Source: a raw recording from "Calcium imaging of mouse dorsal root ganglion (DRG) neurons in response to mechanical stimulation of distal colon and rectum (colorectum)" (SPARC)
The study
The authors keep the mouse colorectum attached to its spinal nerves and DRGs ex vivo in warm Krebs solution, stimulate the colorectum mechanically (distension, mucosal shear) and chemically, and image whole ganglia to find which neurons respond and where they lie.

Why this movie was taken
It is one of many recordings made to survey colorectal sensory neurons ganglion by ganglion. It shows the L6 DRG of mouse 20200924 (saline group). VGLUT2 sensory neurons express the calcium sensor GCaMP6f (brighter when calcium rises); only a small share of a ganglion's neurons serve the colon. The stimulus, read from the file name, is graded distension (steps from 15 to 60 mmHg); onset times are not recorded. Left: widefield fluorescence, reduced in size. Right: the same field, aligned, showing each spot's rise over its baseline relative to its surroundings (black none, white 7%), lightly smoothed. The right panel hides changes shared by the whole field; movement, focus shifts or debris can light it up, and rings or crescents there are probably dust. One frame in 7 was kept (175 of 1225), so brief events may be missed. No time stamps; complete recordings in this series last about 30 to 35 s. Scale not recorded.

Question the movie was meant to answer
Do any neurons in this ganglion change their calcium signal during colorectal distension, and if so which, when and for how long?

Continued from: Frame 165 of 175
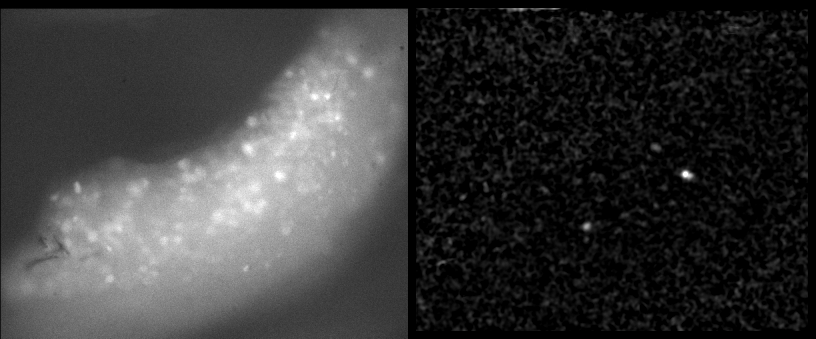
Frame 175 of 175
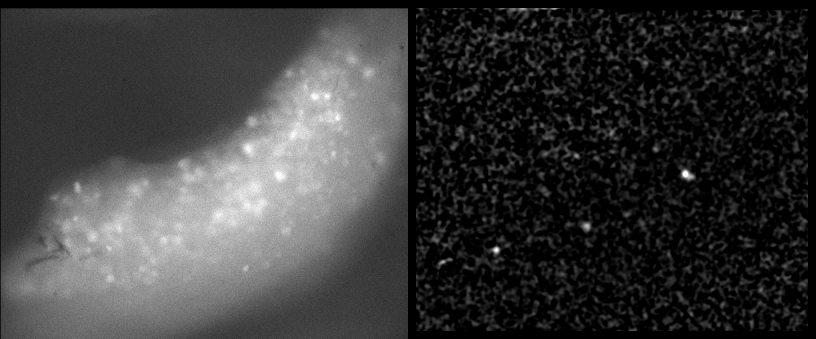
The first neuron, beside the dark fibres, fires a fifth bout as the recording ends, this time without any displacement of the ganglion. Its soma builds on a faint rise, peaks within about 0.8 s, dips and recovers, as uneven firing would produce. The debris edge nearby also returns, but it strengthens when the spot dips, so debris explains the rise less well than calcium entry. The final recovery is less certain because background noise increases in that frame. With no sign of a stretch, this bout is probably spontaneous or driven by gut contraction.

The third neuron, mid-ganglion, stays raised to the end without recovery. The second stays silent.

Overall, the first two neurons fired mainly around four growing displacements of the ganglion, each held for about 5 s, which probably mark the four distension steps. The third joined at the third displacement and never recovered. This timing makes distension the likely main drive for the first two, although the first neuron's final bout shows it can fire without one, and no pressure record proves the link.

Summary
Stretching the colorectum opens mechanically gated channels in sensory endings. If the spikes reach DRG somata, calcium enters and GCaMP6f brightens. Times are approximate, taking the recording as about 35 s.

The ganglion itself was displaced four times, at about 1.6–6, 8–13, 15–19 and 21–26 s, each time farther (roughly one soma diameter, rising to three), and moved most of the way back between. Published distensions in this preparation use four 5 s steps of 15, 30, 45 and 60 mmHg [PMC6513768], and two other recordings of this ganglion show the same staircase. The displacements therefore probably mark the pressure steps. Offsets shared by many somata came and went with them.

The first neuron, near the dark fibres, rose right after the first three displacements, faded during or after each hold, was seen raised again as the fourth ended, and fired once more at the end. The second, near the outer margin, was raised at about 3–13 s, then in repeated bursts at about 15–24 and 25–28 s. A third, mid-ganglion, climbed slowly from about 15 s and stayed up. Most neurons showed no separable response, although small or field-wide changes would be missed.

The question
Yes, a few neurons changed. The first had five bouts of about 2 to 6 s (frames 19, 45, 98, 132 and 175); the second was active around all four displacements (frames 40, 98, 109 and 129) and briefly after the last (frame 136); the third stayed raised for about 20 s (frames 78 to 175). The third is a spot on the flank of a bright soma: it rose while that soma did not, and kept its place through the later movements, so a position offset fits poorly.

Distension is the likely drive for the first two, because onsets followed the displacements by about 0.2 to 1.6 s. A low-threshold pattern would fit the second. It is not proven: there is no pressure trace, the first neuron's last bout had no displacement, and in another recording of this ganglion what are probably the same two neurons also fired between and after displacements. During the fourth hold (frame 119) defocus may have hidden the first neuron.

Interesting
1. The first neuron adapted within a held displacement (frames 50 to 64) yet restarted at the next. It may be an adapting stretch afferent with some spontaneous firing. Confidence is moderate. Recording pressure with imaging, and repeating steps in random order and with the nerve cut distal to the ganglion, would test this.

2. The third neuron began at the third displacement and never recovered. It could be a high-threshold afferent with prolonged firing, or a cell that clears calcium poorly. A mid-ganglion disc also strengthened at each return while other offsets weakened (frames 37, 70, 102 and 175). Confidence is moderate for the third's calcium rise, low for its cause and for the disc. The third's rise was not seen in the other recordings. A nerve block and a calcium-insensitive marker would separate firing, slow clearance and offset.

3. Gut tension seems to pull on the ganglion in proportion to the step. It might also excite somata or axons directly, so some responses need not begin in the gut wall. Movement is certain, its cause is inferred, and direct excitation is a guess. Clamping the nerve during distension, or tugging it without distension, would test this.

